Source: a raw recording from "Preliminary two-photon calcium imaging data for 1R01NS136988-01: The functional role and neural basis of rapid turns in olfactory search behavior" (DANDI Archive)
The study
In the fruit fly central complex, GLNO neurons relay self-motion information through the paired noduli to EPG compass neurons, which track heading. The authors image left and right GLNO neurons in tethered flying flies during mechanical or visual stimulation simulating rotation at different speeds, to study how mechanosensation helps estimate self-rotation during rapid flight turns (saccades).

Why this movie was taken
It is one recording of many in that collection, from a mechanosensory session with a 3-day-old female Drosophila (sub-07; R76E11-Gal4 driving UAS-GCaMP7f and UAS-tdTomato). The two noduli lie one above the other; which is the fly's left is not stated. Left panel: GCaMP7f, brighter with calcium. Right panel: tdTomato, activity-independent reference, same field. Channels were assigned from their dynamics because the file's labels appear swapped. The clip is an excerpt (raw frames 949-1890 of 2275), 0 to 59.67 s, 157 frames about 0.38 s apart, each averaging 6 raw frames, background-subtracted and smoothed. Contrast is fixed but differs between panels; no motion or bleaching correction was made for this clip. Scale, stimulus times and wing movements are not available; the picture may be rotated or mirrored.

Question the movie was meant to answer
Does GCaMP signal in the two noduli change over the minute, does it do so similarly or differently in each, and does the tdTomato reference show the same changes?

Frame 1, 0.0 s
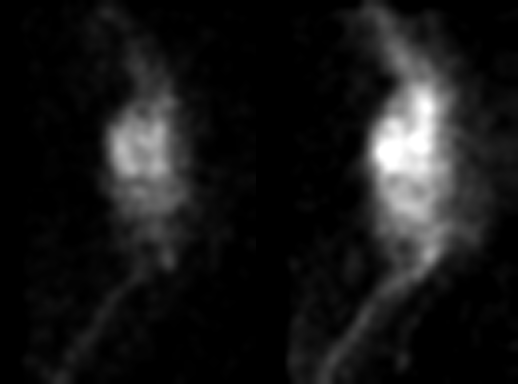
GLNO neurons carry self-rotation signals into the paired noduli, the small central-complex neuropils where their terminals form the two dense, adjoining patches in this frame. In light-microscopy work, each GLNO gathers input in the lateral accessory lobe and gall and ends as boutons in the nodulus on its own side (PMC6283239); the connectome shows it contacting PEN neurons (PMC9477501), which in turn push the EPG heading bump around the compass (PMC5440168). Because the fly has a left and a right population, turning could be encoded as a difference between the noduli, while a shared drive such as arousal or flight would move both together. The experiment asks whether mechanical stimulation simulating rotation, without relying on visual motion, engages this pathway.

At the start, GCaMP7f is about two and a half times brighter in the upper nodulus than in the lower one. tdTomato favours the upper side too, but less than twofold, so more labelled membrane or a better focal plane could explain much of the difference while leaving room for more calcium in the upper terminals. tdTomato also fills the processes leaving both ends, probably the GLNO neurites, where GCaMP is faint. A single frame gives no resting level, so calcium activity has to be judged from how each nodulus changes relative to its own reference.

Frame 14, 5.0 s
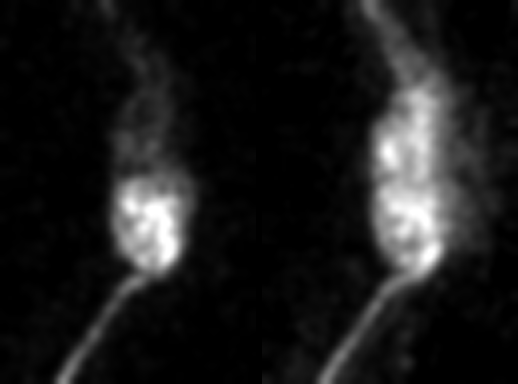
The two GLNO populations are active in alternation rather than together. Calcium in the lower nodulus about doubles by 0.8 s while the upper one loses more than half, but the upper terminals are already level again by 1.5 s. They peak at 2.3 s not far below their starting brightness, then decline until both sides are low at 4.2 s. Between 4.2 and 5.0 s GCaMP7f in the lower terminals surges about fivefold while the upper stays dim. The lower neurite follows its terminals rather than leading them: it is still dim at 4.6 s, when the terminals have begun to rise, and brightens by 5.0 s. Calcium there probably builds up more slowly, so it gives no sign of spikes before the synapses show them.

This side-to-side switching is what a turn-direction signal would look like, but without stimulus or wing timing, mechanosensory drive and the fly's own steering can't be told apart. tdTomato shifts too, and it changes in nearly the same fixed proportion to GCaMP in the upper loss at 0.8 s and the lower surge at 5.0 s. GCaMP light leaking into the reference channel would do this; a focus change should instead scale each nodulus by its own brightness. The upper nodulus's initial lead was therefore largely real activity.

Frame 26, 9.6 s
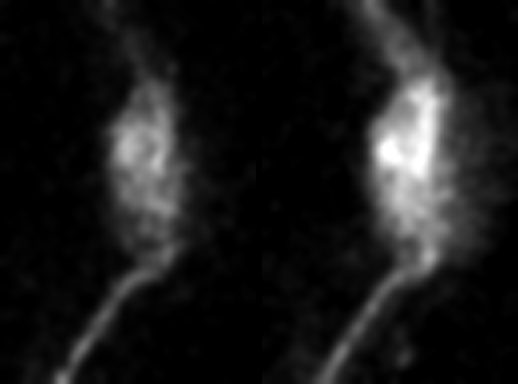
The GLNO populations keep trading activity, and the lower side goes through a second bout before the balance flips. Calcium in the lower terminals stays high to 5.7 s, falls through 6.5 s and matches the upper nodulus at 7.3 s, when the upper side briefly doubles. The lower side then climbs again to a peak at 8.4 s and is already easing at 8.8 s, when its neurite is brightest, while the upper drops to its lowest level so far. By 9.6 s the lower terminals have lost more than half their signal and the upper ones have surged about fourfold, as bright as at the start.

Because each side loses calcium as the other gains it, both probably have ongoing activity that opposite-signed drive or mutual inhibition pushes up and down. Shared arousal alone would not do this. The lower side's fall, spread over about 1.2 s from its peak, fits firing stopping abruptly, with GCaMP7f decay following.

At 9.6 s tdTomato also brightens in the upper nodulus, by about the amount expected if the same share of GCaMP light leaks into the reference as in the lower surges. Movement therefore need not be invoked for this switch, which is a strong upper bout.

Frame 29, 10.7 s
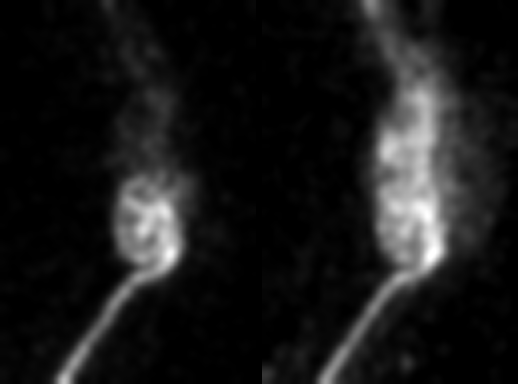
The GLNO populations switch again, and the lower side retakes the lead within about 0.8 s, so the upper side's strong bout lasted only about a second. At 9.9 s the upper terminals are fading but still ahead. By 10.3 s the lower terminals surge while the upper side loses half its calcium, and by 10.7 s the upper side is almost silent. The lower neurite brightens over the same interval, a little more gradually than its terminals. Opposite-signed input or mutual inhibition still fits best, and a fast reversal like this could carry a rapid change in turn drive, though its trigger is unknown.

tdTomato also moves back toward the lower nodulus, mostly in the proportion expected from GCaMP light leaking into the reference channel: at 9.9 s upper tdTomato dips only slightly because upper GCaMP has dipped only moderately. The upper terminals keep a strong tdTomato signal at 10.7 s while their GCaMP7f nearly vanishes, so lost labelling or focus cannot explain their silence.

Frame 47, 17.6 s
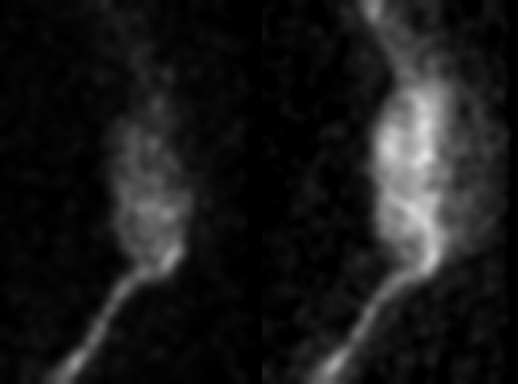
The lower GLNO population now fires in repeated bouts, while the upper one makes only weak gains between them and never clearly leads. Calcium in the lower terminals peaks at 11.1 s and wanes until both noduli are near their floor at 13.4 to 13.8 s. The lower side then surges to 14.5 s, falls by 15.7 s, fires a third bout from 16.1 to 17.2 s and is dropping at 17.6 s. The upper terminals are dim during the surges and recover slightly in the later lulls, but hardly at all in the first, deepest one. Release from the lower side's activity is therefore not enough to excite them. The two sides still look oppositely driven, though unequally; perhaps repeated stimuli or turns favour one direction, but neither can be identified here.

With GCaMP leakage allowed for, tdTomato in the lower nodulus hardly changes through the collapse, so that loss is calcium. At 14.2 s the lower neurite is at its dimmest while its terminals are already bright, then brightens over the next 0.8 s; it also fades later than the terminals after 11.1 s. A slower calcium rise and decay in the axon explains this better than a focus change.

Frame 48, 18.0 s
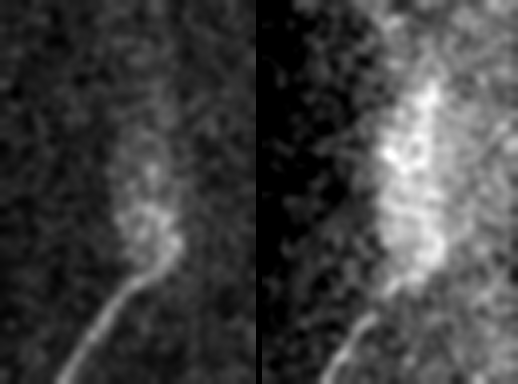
The GLNO populations show no new calcium bout here. With the raised background allowed for, the lower terminals stay at a little over half their 16.4 s level and about twice the upper ones, almost exactly as at 17.6 s. That pause in their fall may be weak continued firing, but it is not a renewed surge.

The abrupt change is not neuronal: background rises across tissue outside the labelled arbors, strongly in the tdTomato channel and slightly in GCaMP. An activity-independent protein cannot be made or spread that far in 0.4 s, so stray light or a detection change is more likely, perhaps with some loss of focus. The lower neurite appears interrupted in tdTomato but stays continuous in GCaMP7f, so the process is not broken. At this moment the reference is a poor guide to focus or labelling, and a ratio to tdTomato could falsely suggest falling calcium.

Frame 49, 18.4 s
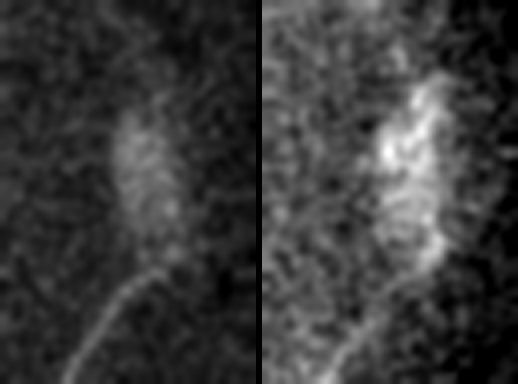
The balance between the two GLNO populations tips toward the upper side. With the raised background allowed for, calcium in the lower terminals nearly halves, most clearly where their neurite enters, while the upper terminals gain by about half. Neither population is strongly active. The lower side's edge at 18.0 s was probably residual calcium or weak firing that has now ended. Opposite-signed drive still fits, but a single step measured through haze is weak evidence for it.

tdTomato keeps the upper nodulus brighter in both frames, so its steady labelling does not account for the GCaMP change, though the lower entry and neurite shift slightly and movement may contribute. The tdTomato background haze jumps to the opposite side of the arbor, which supports stray light or a detection artefact over any tissue response. The lower neurite is again continuous in tdTomato, confirming that its apparent gap was not a break.

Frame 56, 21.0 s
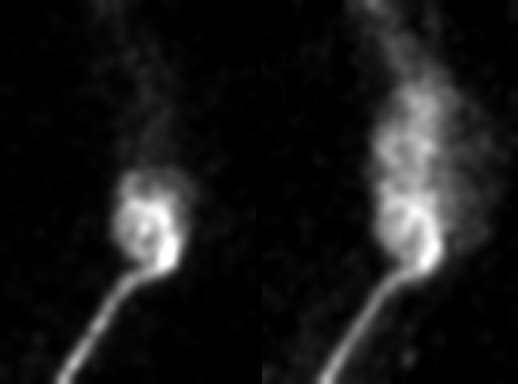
The upper GLNO population first completes a bout of its own, then the lower one starts another strong one as the upper falls nearly silent. The lower terminals regain some calcium at 18.7 s, but the upper ones keep climbing through 19.1 s and by 19.5 s, with the haze nearly gone, clearly lead at close to twice the lower level. One frame later the balance flips: at 19.9 s the lower side has more than doubled and the upper has halved. The lower terminals climb to 20.7 s and stay high at 21.0 s while the upper side fades to silence. The signal stops sharply at the border between the noduli, as expected if the two populations are driven separately. This fits opposite-signed input or mutual inhibition, with an unknown trigger.

At 21.0 s tdTomato still fills the silent upper nodulus, so lost labelling cannot explain the GCaMP7f drop there. The lower tdTomato gain matches the share of GCaMP light expected to leak into the reference. The lower neurite brightens more slowly than its terminals and is still rising at 21.0 s, after they have peaked, which again suggests slower calcium handling in the axon.

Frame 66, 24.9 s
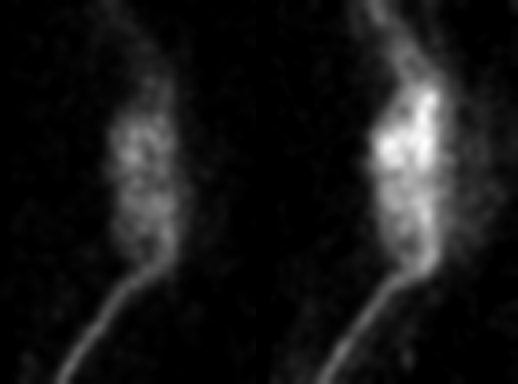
The lower GLNO population ends one bout, falls quiet, then fires a second brief one before the balance shifts back toward the upper side. Calcium in the lower terminals drops by 21.8 s and is low from 22.2 to 23.3 s. It starts rising by 23.7 s, surges by 24.1 s and falls to less than half by 24.9 s. The upper terminals recover from 24.5 s, just as the lower ones fall, and are moderately ahead at 24.9 s.

The upper side stays at its floor throughout the 22.2 to 23.3 s lull, so the lower side falling quiet is not enough to make it rebound. This weakens simple mutual inhibition; the upper side probably also needs its own excitatory drive, such as a turn signal of opposite sign.

tdTomato in the lower terminals falls by about a third in the collapse to 22.2 s and brightens in the upper nodulus at 24.9 s, both close to the amount expected from GCaMP light leaking into the reference. The calcium loss and the upper recovery are therefore largely real. The lower neurite rises late and only modestly around the brief 24.1 s surge, as a compartment with slower calcium changes would.

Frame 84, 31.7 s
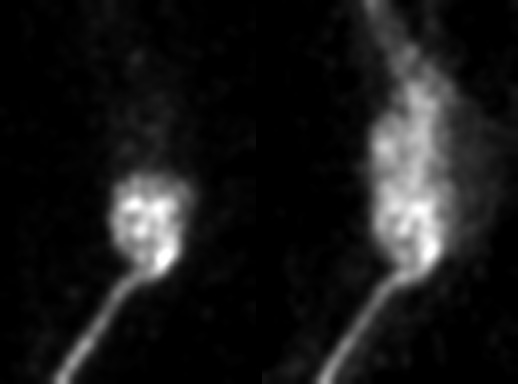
The lower GLNO population fires two more strong bouts, while the upper one loses its brief recovery and does not regain it. The upper terminals stay moderately ahead to 25.6 s, then halve at 26.0 s as calcium in the lower ones begins to rise; the two changes cannot be separated in time here, so either shared opposite drive or inhibition could end the upper side's turn. The lower side surges by 26.4 s, peaks at 27.2 s, falls by 28.3 s, is quiet from 28.7 to 30.2 s and climbs again through 30.6 to 31.7 s.

The upper side barely responds in that second-and-a-half lull, again suggesting that release from inhibition alone does not activate it. Repeated one-sided turn drive would fit, but so would a stimulus that mainly excites one population.

tdTomato brightens in the lower nodulus in both surges in the same proportion to GCaMP7f as before, as leakage of GCaMP light would produce, and it still fills the nearly silent upper nodulus. The lower neurite stays bright at 28.3 s after its terminals have faded and is dim by 29.5 s, consistent with a slower calcium decay in the axon rather than a change of focus.

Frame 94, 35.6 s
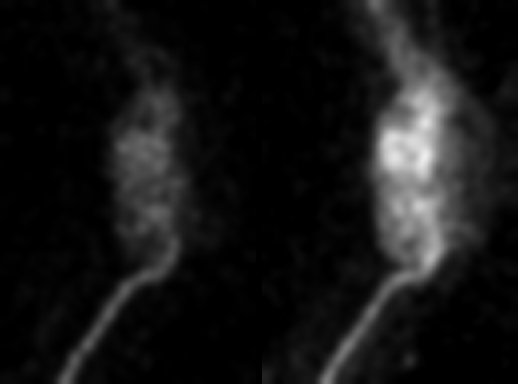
The lower GLNO population fires one more bout before activity passes back to the upper side. Calcium in the lower terminals holds to 32.1 s, falls to 32.9 s, surges again by 33.7 s and drops by 34.4 s. It holds at a modest level to 34.8 s, then fades further by 35.6 s as the upper terminals, silent until then, recover to slightly above it. Even this modest recovery suggests that the drive has shifted, probably by removing excitation from the lower side while adding some to the upper. The upper side stays nearly silent through the partial lulls at 32.9 and 34.4 s, but because the lower side never fully quiets then, release from inhibition remains possible.

tdTomato brightens slightly in the upper nodulus at 35.6 s, and more in the lower one at 33.7 s. Both gains are in proportion to the GCaMP7f change, so leakage of GCaMP light into the reference explains them without movement, and the upper recovery is probably real at its measured size.

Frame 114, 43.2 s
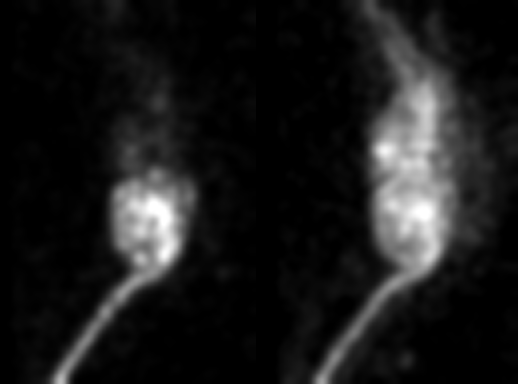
The upper GLNO population holds the lead and then fires a brief strong bout, matching its level at 0 and 9.6 s, so it can be driven hard. Its terminals stay about half active from 35.6 to 37.9 s while calcium in the lower ones drains to near its floor. They surge at 38.3 s, fall by 39.0 s and keep a small lead to 39.8 s. The lower side makes a modest rise from 40.2 to 41.7 s, fades at 42.1 s, then surges by 42.8 s and stays high at 43.2 s while the upper stays weak. At 42.1 s the upper side is nearly silent and the lower low, yet only the lower one fires next. Each side therefore probably receives its own excitation, as opposite turn signals would provide, and mutual inhibition may still sharpen the contrast.

tdTomato brightens in the upper nodulus at 38.3 s and in the lower one at 43.2 s, both close to the expected leak of GCaMP light, so movement is at most a small part of either bout. The lower neurite's GCaMP nearly vanishes at 38.3 s and is strong at 43.2 s, slightly after its terminals, supporting axonal calcium that follows firing.

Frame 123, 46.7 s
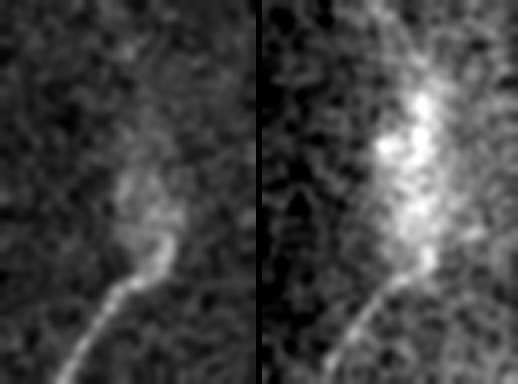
The lower GLNO population pauses only briefly, fires another strong bout, then falls quiet. Calcium in its terminals falls from 43.2 to 44.4 s, when the two noduli are similarly dim, surges by 45.1 s and stays high through 45.9 s before collapsing by 46.7 s. The upper terminals recover somewhat in the lull, to 44.8 s, and fade as the lower side surges. That fits opposite-signed drive again favouring the lower side, so the strong upper bout at 38.3 s did not start a lasting reversal.

tdTomato's rise in the lower surge matches the share of GCaMP light that leaks into the reference, so the swing is almost all calcium. At 46.7 s background rises outside the arbors in both channels, as at 18.0 s, probably from stray light or a detection change. With that background removed, the lower terminals have lost more than half of their GCaMP7f while their tdTomato falls by only about a tenth, so the collapse is real. The lower neurite now outshines its terminals, as expected if its calcium decays more slowly than theirs.

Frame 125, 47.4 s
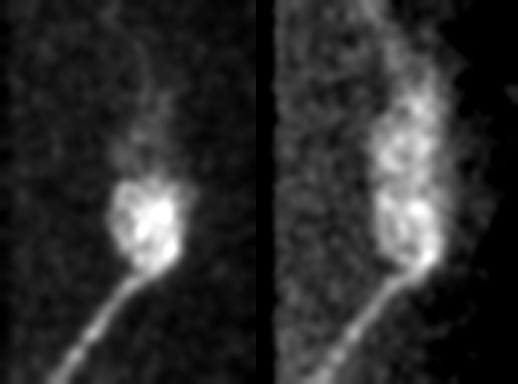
The lower GLNO population fires again after less than a second of apparent quiet. Calcium in its terminals is low at 46.7 s, still modest at 47.0 s, then more than doubles by 47.4 s, while the upper terminals stay weak. A rise this fast is plausible for GCaMP7f reporting a burst of spikes, and its confinement to one nodulus fits one-sided excitation, perhaps another turn signal of the same sign. The upper side made no clear gain in the pause, which again argues against simple rebound from inhibition.

The arbor blurs at 47.0 s, and tdTomato in both noduli loses up to about a quarter of its strength through the haze, so focus or detection is briefly worse and the depth of the pause is somewhat exaggerated. The surge itself is not a return to focus: once background and GCaMP leakage are removed, lower tdTomato does not recover between 47.0 and 47.4 s, while GCaMP7f jumps.

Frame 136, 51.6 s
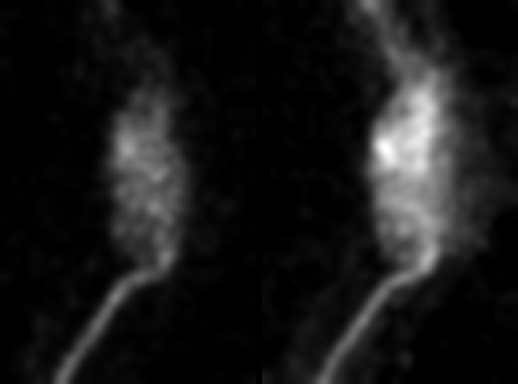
The lower GLNO population sustains its activity for about 3.5 s, the longest bout described so far, then shuts down as the upper side switches on. GCaMP7f in the lower terminals stays high from 47.4 to 50.9 s, broken by one sharp dip of about 40% at 48.6 s and a shallower one at 50.1 s, while the upper terminals are nearly silent. Because the terminals elsewhere lose most of their signal within about a second when a bout ends, the plateau probably reflects continued or rapidly repeated spiking, as prolonged turn drive could produce. It also outlasts the background haze, so the 47.4 s surge wasn't just an effect of cleaner detection.

By 51.6 s the upper terminals have jumped about fourfold and lead the falling lower ones, fitting withdrawal of lower excitation with some added to the upper. tdTomato again brightens in the upper nodulus and dims in the lower, both by about the amount that leaking GCaMP light predicts, so the switch is essentially calcium. The lower neurite loses GCaMP7f later than its terminals: it is still bright at 51.3 s, when they have already dropped sharply.

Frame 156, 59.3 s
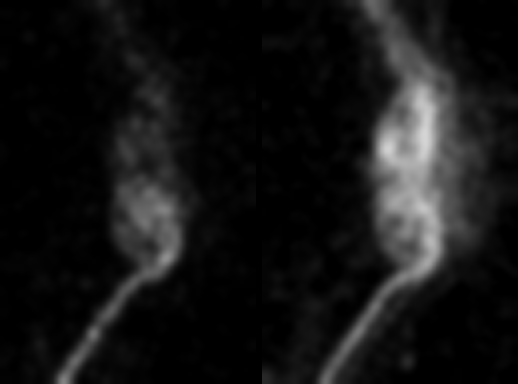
The upper GLNO population holds the lead for nearly 6 s, its longest turn in the clip, before the lower side fires again. The upper terminals rise further to 52.4 s and stay near 80% of their best level to about 55.8 s, much longer than their earlier brief bouts, while calcium drains from the lower ones to near its floor. Sustained firing on this side, as prolonged drive of the opposite sign would produce, explains the plateau. Both are dim by 56.6 s; the upper side flickers up once at 57.4 s, then the lower side takes over from 57.8 s and peaks at 58.5 s with the upper nearly silent. It eases to a modest lead by 59.3 s. Passing through a quiet spell, with the upper side stirring before the lower fires, again suggests separate, opposite-signed excitation, with mutual inhibition optional.

tdTomato follows each change at the usual fraction, as leaking GCaMP light would make it, so movement explains little. The lower neurite's GCaMP nearly vanishes by 56.6 s and returns just after the terminals. It stays bright at 59.3 s as they fade, consistent with its slower time course.

Over the minute, the noduli change differently and often oppositely, and most of what tdTomato shows is leakage of the same signal.

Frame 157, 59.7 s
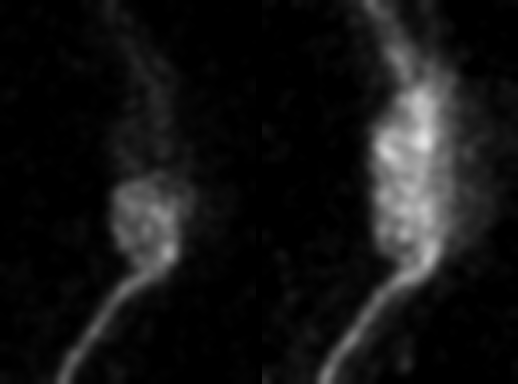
The lower GLNO population stays moderately active while the upper one falls nearly silent, so the clip ends with the balance tipped further toward the lower side. The upper terminals' faint GCaMP7f at 59.3 s drops to its floor, and the lower terminals gain slightly and end sharply at the border between the noduli, so the easing at 59.3 s was a partial dip rather than the end of the bout. The upper loss without a matching lower surge probably reflects withdrawal of the upper side's own excitation, although ongoing inhibition from the lower side could also contribute.

tdTomato still fills the upper nodulus brightly, so lost labelling cannot explain its GCaMP7f drop. The lower nodulus's small tdTomato gain is about what its GCaMP rise would leak into the reference, so no focus change is needed. The lower neurite's GCaMP7f is still falling as its terminals turn up, in keeping with its delayed response.

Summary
GLNO neurons bring self-rotation signals to the noduli. In connectome work they contact PEN neurons there (PMC9477501), which shift the EPG heading bump (PMC5440168). A left-right difference in GLNO activity could therefore signal turn direction. Here the two populations mostly took turns. The upper side led at 0 s and again around 2.3 s, calcium surged in the lower terminals at 5.0 and 8.4 s, and the upper side fired a one-second bout at 9.6 s. Lower bouts then dominated, peaking near 11.1, 14.5, 16.4, 20.7, 24.1, 27.2, 32.1 and 33.7 s, with the upper side answering at 19.5 s and more weakly at 24.9 and 35.6 s. The upper population surged at 38.3 s, lower bouts returned at 42.8 and 45.1 s, and a long one ran from 47.4 to 50.9 s. The upper side then held its longest lead, 51.6 to 57.4 s, before the lower side was active from 57.8 s to the end. Opposite-signed excitation, perhaps sharpened by mutual inhibition, probably explains this.

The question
Yes: GCaMP7f changes repeatedly in both noduli, roughly sixfold between floor and peak in each, and mostly in opposite directions (correlation about -0.5). The clearest evidence is the upper bouts at 9.6 and 38.3 s, the lower surge at 19.9 s and the handover at 51.6 s. The sides also share quiet moments, as at 13.4, 23.0 and 29.5 s. tdTomato shows a weaker copy of the same changes. Leaving out the hazy frames, it tracks GCaMP frame by frame (correlation 0.98 lower, 0.91 upper) with the same absolute slope in both noduli, despite their different tdTomato levels. Leakage of GCaMP light into the reference channel fits this better than movement. Once that share is removed, tdTomato scatters by only about 5%, with no seesaw between the sides. The calcium changes are therefore real, and dividing by raw tdTomato would understate them. Background haze (18.0 to 18.7 and 46.7 to 47.4 s) makes amplitudes less certain there. The movie cannot say what caused the changes.

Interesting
First, the lower population leads for about 70% of this clip, though both sides reach a similar multiple of their own floor, so weak expression on the upper side is an unlikely reason. In another recording from the same fly the sides shared the lead almost evenly. A temporary turning bias or one-sided stimulus seems likely, moderately sure. Aligning calcium with wing and stimulus records, and reversing stimulus direction, would test it.

Second, the upper side often stays weak when the lower falls quiet (13.4, 22.2 to 23.3, 28.7 to 30.2 s). Separate excitation of each side seems likely, moderately sure; inhibition may still contribute. Silencing one population while recording the other would test it.

Third, the lower neurite's calcium usually trails its terminals by about 0.4 s and fades later, which is why it outshines them at 46.7 s. Slower calcium entry or clearance in the axon, or spread from the terminals, could cause this. I am fairly sure of the lag, not its cause. Faster imaging along the axon, paired with voltage imaging, could separate these.

